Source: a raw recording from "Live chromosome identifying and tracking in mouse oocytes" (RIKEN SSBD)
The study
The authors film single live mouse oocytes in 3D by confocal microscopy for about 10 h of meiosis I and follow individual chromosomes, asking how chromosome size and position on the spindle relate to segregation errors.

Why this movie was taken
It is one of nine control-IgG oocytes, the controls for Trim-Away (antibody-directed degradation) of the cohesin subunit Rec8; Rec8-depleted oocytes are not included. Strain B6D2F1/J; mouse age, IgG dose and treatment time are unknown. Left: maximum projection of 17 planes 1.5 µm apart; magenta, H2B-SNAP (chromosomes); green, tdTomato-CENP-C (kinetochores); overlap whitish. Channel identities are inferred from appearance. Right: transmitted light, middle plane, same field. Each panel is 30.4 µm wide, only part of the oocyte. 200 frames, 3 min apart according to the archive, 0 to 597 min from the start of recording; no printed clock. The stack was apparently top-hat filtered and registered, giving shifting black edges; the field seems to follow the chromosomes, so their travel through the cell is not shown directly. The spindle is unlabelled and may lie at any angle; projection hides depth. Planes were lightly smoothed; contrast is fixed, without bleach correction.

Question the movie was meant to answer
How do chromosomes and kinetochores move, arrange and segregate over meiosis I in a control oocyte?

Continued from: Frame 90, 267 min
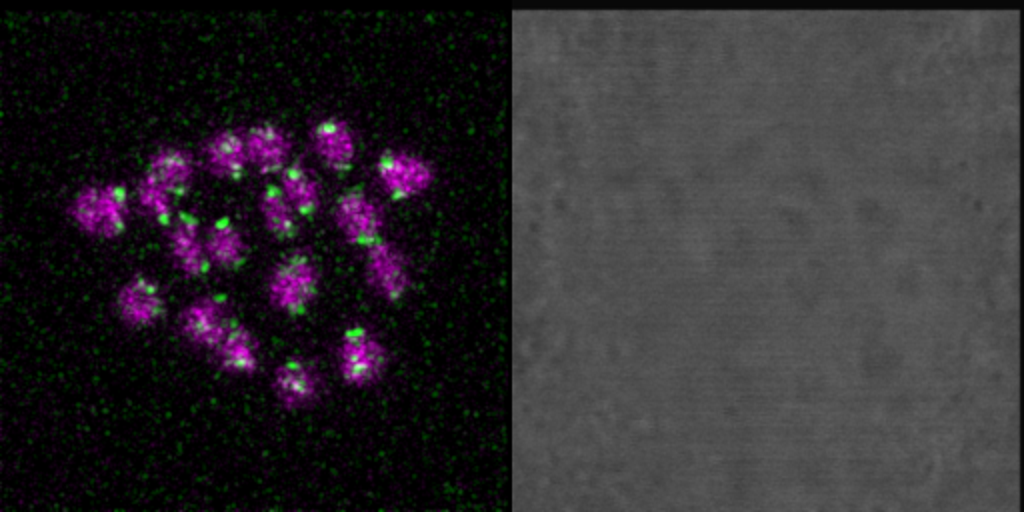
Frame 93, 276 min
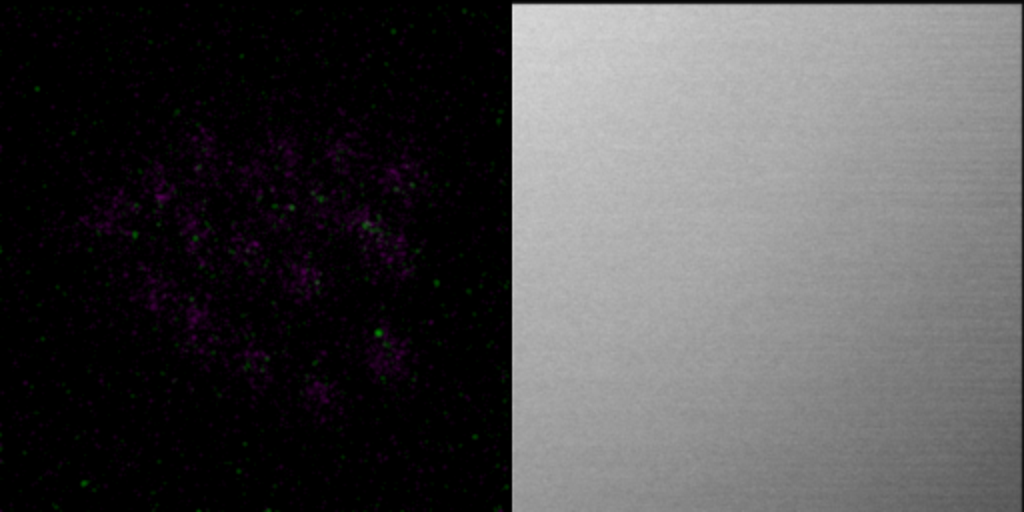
The oocyte is still in prometaphase I, with its bivalents increasingly readable as stretched along one axis but not gathered into a plate. At 270 min about 19 bodies are separable, and at least six inner bivalents carry CENP-C at opposite ends, roughly parallel and about 2 to 3 µm apart. They include the two from the former column, which are now more clearly separated. This strengthens the case for homologous kinetochores being pulled toward opposite poles along a common spindle axis, with chiasmata resisting, although attachments are unseen and stability is unproven.

Two bivalents at the group's edge part at 270 min but lie close together again at 273 min, so their separation was a brief shift or tilt, not a settled move.

From 273 min both markers fade together, and by 276 min transmitted light is bright and featureless. Faint H2B keeps the same broad layout, so this is optical again and says nothing about kinetochore loss, decondensation or anaphase.

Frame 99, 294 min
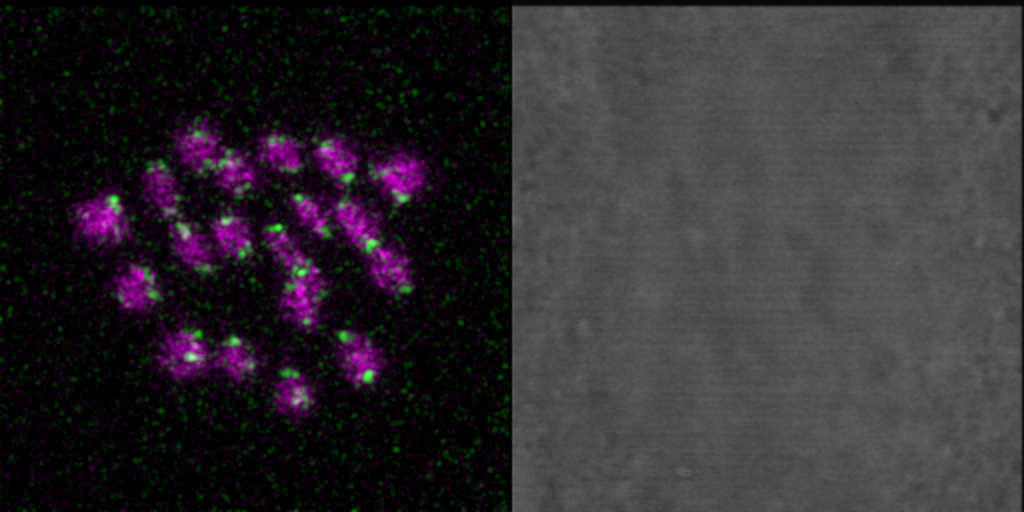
The oocyte is still in prometaphase I, holding its bivalents in a loose, three-dimensional array with a common kinetochore axis rather than a plate. The layout seen before the fading returns: by 294 min about 19 bodies are separable across roughly 21 by 18 µm, so no anaphase or decondensation was hidden. Both markers stay weak, weakest around 285 min, and recover together by 291 min, so the brighter CENP-C is not evidence of new recruitment.

Inner bivalents slide end to end again. Near the centre, a slender bivalent and its lower neighbour close the gap between them by 291 min, and the neighbour turns toward the same line. Each now carries CENP-C at both ends, about 3 µm apart, and similar pairs lie roughly parallel elsewhere, including an outlying bivalent at about 2.8 µm. This fits homologous kinetochores pulled toward opposite poles at different positions along the spindle. Stretch without alignment suggests that congression lags behind tension, though projection could stack bivalents from different depths, and attachments remain unseen.

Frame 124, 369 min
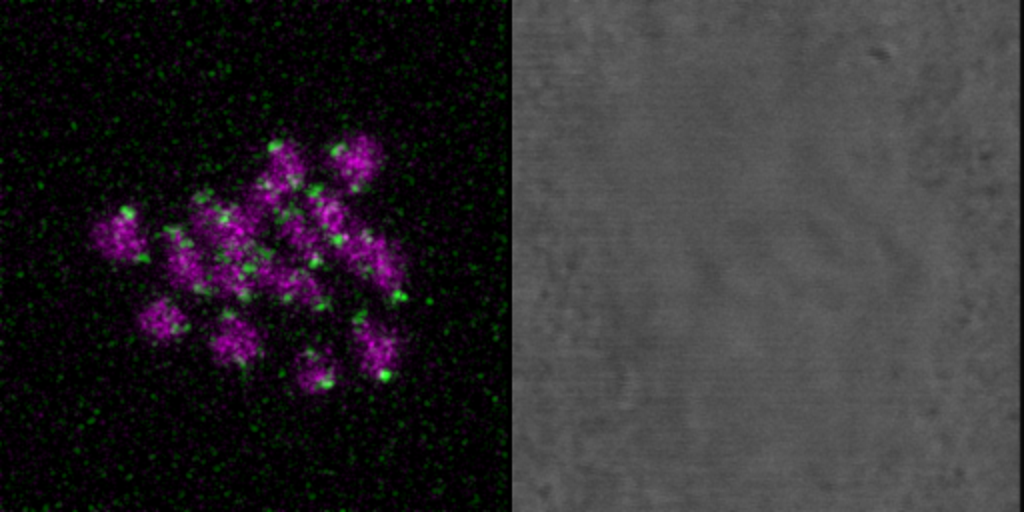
The oocyte is drawing its bivalents closer together in late prometaphase I, perhaps the start of congression, but it has neither a plate nor any sign of anaphase about 5.7 h after probable envelope breakdown. The gathering is modest and not steady. Around 333 min two bivalents stand off from the rest, stretching the group to about 22 to 23 µm; by 345 to 348 min they lie near the others again, and by 369 min the group spans about 19.5 by 15 µm, against 21 by 16.5 µm at 294 min. Bivalents that stray and return would fit attachments still being made and lost, though turning of the group could also bring them nearer in projection.

The inner bivalents keep exchanging places as they gather. The end-to-end central pair overlaps into one rounded body by 306 min, and a gap beside the central row at 330 min closes by 345 min as bivalents reshuffle. By 369 min most inner bivalents crowd into one mass, while about six stay separate around it. Fewer bodies are separable, but overlap in depth could add to this.

Several bivalents still carry CENP-C at opposite ends along the earlier shared axis; one outer pair is about 3.6 µm apart. Opposing spindle pulls therefore probably persist during compaction, though stable biorientation remains unproven. Both markers and transmitted light dim together at 318 and 327 min, again optically.

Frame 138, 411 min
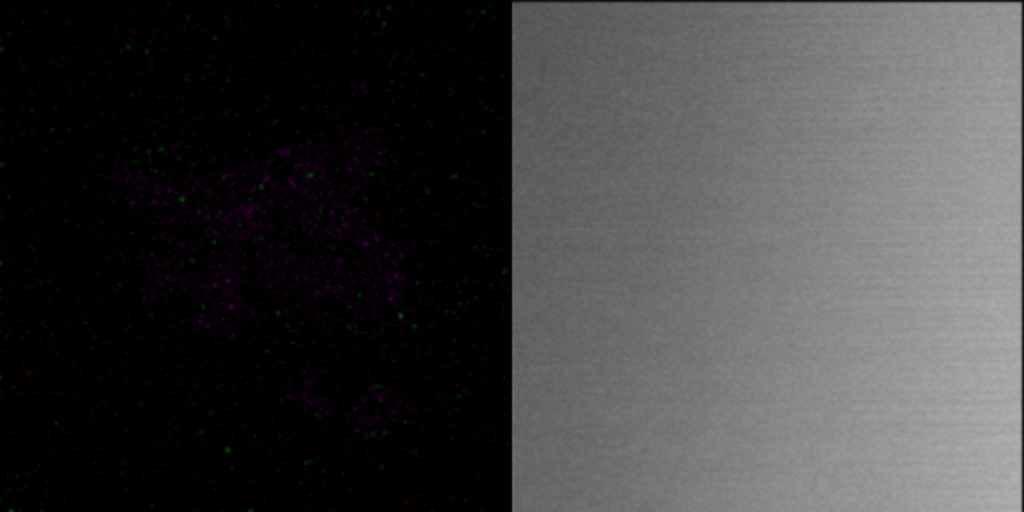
The oocyte remains in prometaphase I. Its bivalents crowd together only briefly, so the possible start of congression noted at 369 min now looks more like overlap or a passing rearrangement. By 384 min the inner mass has opened into distinguishable bodies, and by 396 min a gap separates one inner cluster from a curved, end-to-end chain. The group stays about 19 to 20 by 15 to 16 µm until then, without a plate.

Most outer bivalents keep their places while inner ones exchange neighbours, but from 399 min two at one end of the group move away from the rest, and the longest span grows to about 22 µm by 402 min. They are probably uncongressed bivalents drawn away from the equator, though turning in depth could exaggerate the gap. One outer bivalent keeps CENP-C at opposite ends, still about 3.5 µm apart at 396 min, which fits homologous kinetochores under sustained opposing pulls. Elsewhere, attachments are probably still being corrected, though microtubules are unseen.

Both markers dip reversibly at 381 and 387 min. By 405 min they have nearly vanished and transmitted light is bright and featureless, another optical loss. At 408 min faint H2B still shows the two stray bivalents and no two separating sets, but at 411 min it is too weak to judge chromosome positions or exclude a change.

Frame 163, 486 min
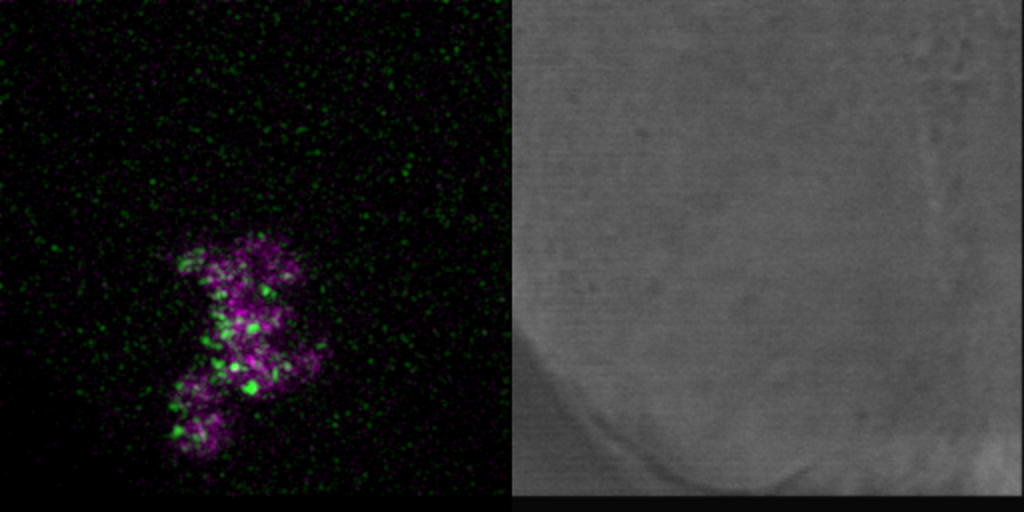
The oocyte gathers its bivalents into a plate-like band, and its homologues then part in anaphase I. At 423 min the bivalents are still separate, many with CENP-C at opposite ends, so the fading hid no division; two lie well apart from the rest and rejoin by 444 min. The group tightens into a band, about 12 by 18 µm at 450 min and 8 by 17.5 µm at 465 min. The band's long axis turns by about 55° between 438 and 465 min, and the earlier kinetochore axis ran along its final length, so the spindle probably turned as congression finished.

Between 468 and 474 min the chromosomes stretch across the band, from about 9 to 16 µm. One strand reaches about 11 µm, with CENP-C near both ends, suggesting homologues parting as separase cuts arm Rec8, though neither is labelled. At 477 min two H2B sets of similar projected area lie about 10 µm apart, and at 480 min at least 17 µm apart. A notch in the oocyte's surface between them at 480 min fits the start of a cleavage furrow. Both markers are dim in these two frames, so a fine bridge or a laggard could be missed.

The field then follows one set, and its partner is out of view from 483 min. At 486 min the followed set carries many CENP-C foci on its side nearest the cortex, with arms trailing, as in a poleward-moving set. It lies about 2 to 3 µm from the oocyte's edge, versus 8 µm for the whole group at 474 min, fitting approach toward polar-body extrusion. The sets cannot be counted, so equal segregation cannot be judged.

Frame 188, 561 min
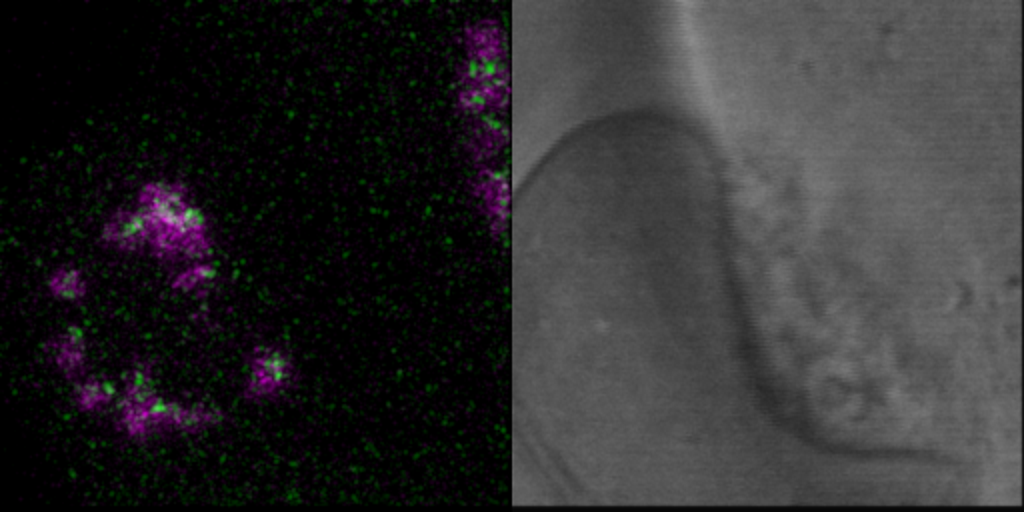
The oocyte has divided its chromosomes and is probably extruding its first polar body, which it appears to finish closing off by 561 min. At 498 min the tracked set is a compact 8 by 10 µm mass inside a smooth, tightly curved lobe roughly 22 by 29 µm, far smaller than a whole oocyte. A sharp boundary separates the lobe from neighbouring cytoplasm at 561 min, fitting cytokinesis, although the actomyosin ring is unlabelled.

Inside the lobe the chromosomes keep changing form rather than spreading steadily. The set opens into a ring or horseshoe by 504 min, is about 19 µm long at 510 min, is back to a mass of 8 by 13 µm at 516 min, and forms an arc about 23 µm long beneath the outer cortex at 522 min. A thin ring that turns, seen by turns face-on and edge-on, could explain part of this, but from 528 min it also breaks into separate clumps, which at 561 min surround an open centre about 15 µm across. Its spindle has probably weakened or disassembled, leaving chromosomes loosely held, while CENP-C persists on most clumps.

From 534 to 537 min a second H2B set with CENP-C comes into the field, and by 561 min it lies across that boundary. It is probably the oocyte's set, the partner that left the field after 480 min. The field edge cuts it off, so equal segregation remains untested.

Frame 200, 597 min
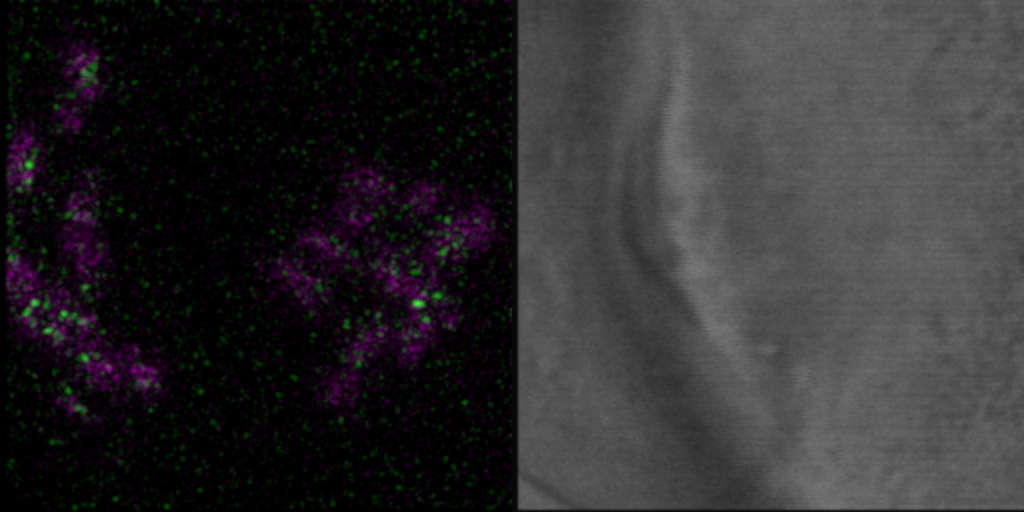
The oocyte has completed the visible separation of meiosis I, with one chromosome set in the probable polar body and one in the oocyte. From 573 min the second set is largely in view; by 597 min it spans about 13 by 15 µm, across the cell boundary from the first. No H2B bridges the gap or lags within it, supporting anaphase I, although the imaged depth is limited. A narrow cleft along the boundary fits nearly complete or finished cytokinesis.

Both sets stay as condensed clumps with CENP-C foci and no new nuclear outline, fitting direct entry into meiosis II. The oocyte's chromosomes form no plate, so its second spindle is probably still assembling. The polar-body ring turns into a column by 573 min, probably by rotating, then loosens into an arc about 22 µm long, fitting weak spindle organisation. The parallel dimming is probably bleaching or depth.

Overlap and field-edge cropping prevent a 20:20 count, and sister pairing remains unresolved, so segregation accuracy in this control cannot be judged.

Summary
Meiosis I sorts 20 crossover-linked bivalents by pulling homologous kinetochores apart until separase cuts arm Rec8. This oocyte begins in prophase arrest, with chromatin around its nucleolus and centromeres probably clustered. At 27 to 30 min a nuclear pool of CENP-C disperses, the nucleolus dissolves and the envelope probably breaks down. Chromatin gathers and condenses by 42 min, then resolves into separate bodies that spread to about 27 µm by 138 min, when about 20 can be traced.

CENP-C at opposite ends of bivalents first appears at 138 min, and many share an axis by 213 min, probably under tension from an unlabelled spindle. Yet bivalents keep exchanging places, without a plate, and two stray from the group as late as 399 to 438 min. From about 450 to 465 min they gather into a band, which turns. Anaphase I starts near 474 min: at 477 min two sets lie about 10 µm apart. One reaches the cortex by 486 min and enters a probable polar body. The other leaves the field after 480 min and returns from 534 to 537 min; by 597 min both remain condensed on opposite sides of a cell boundary, with no new nucleus evident.

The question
The movie answers this partly. It shows arrangement and local movement best: individual bodies spread (84 min), kinetochore foci lie at opposite ends along a common axis (213 and 294 min), and neighbours repeatedly exchange before late gathering (450 to 465 min). It also shows the split itself, in two dim frames (477 and 480 min), with a notch in the surface between the sets, and two sets without a visible bridge or laggard at 597 min.

It does not show whether segregation was accurate. The sets cannot be counted, the partner is out of view for about 50 min, and kinetochores overlap in projection. Field tracking hides travel through the cell, and the unlabelled spindle leaves biorientation inferred. Its timing looks ordinary: the sets part about 7.5 h after nuclear loss, against about 7.2 to 8.7 h in three other controls. One control oocyte still cannot define normal error rates or Rec8's effect.

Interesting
1. CENP-C spreads over chromosome arms at 33 to 36 min, then largely thins to terminal foci by 120 min, as arm signal falls far more than the foci or H2B. The nucleus held free CENP-C before breakdown without coating the arms, and three other controls behave alike, so the switch probably lies in M-phase binding rather than access alone. The pattern is clear, its cause uncertain. Test by inhibiting Cdk1, varying reporter dose, staining endogenous CENP-C and photobleaching arms.

2. Bivalents look stretched about five hours before they form a plate, and keep sliding and exchanging. Tension may come well before stable attachment and alignment. At least one other control holds a plate for about 2.5 h before anaphase, so this one's brief band, some 25 min, may be unusual. I am moderately confident of the order, but not of the mechanism, because tilt alters spacing. Test with 3D kinetochore tracking, labelled microtubules, cold-stable attachment assays and Aurora B/C inhibition.

3. The probable polar-body chromosomes loosen from a mass of 8 by 10 µm at 498 min, through a ring, arcs and clumps that change shape within minutes, to an arc about 22 µm long at 597 min. In three other controls the followed set, in at least one case the oocyte's own, stays compact for about an hour after anaphase. Early spindle loss could untether the polar-body set, or the cortex could draw it outward. The dispersal is clear, its cause is a guess. Test with labelled tubulin and actin, and by perturbing each.

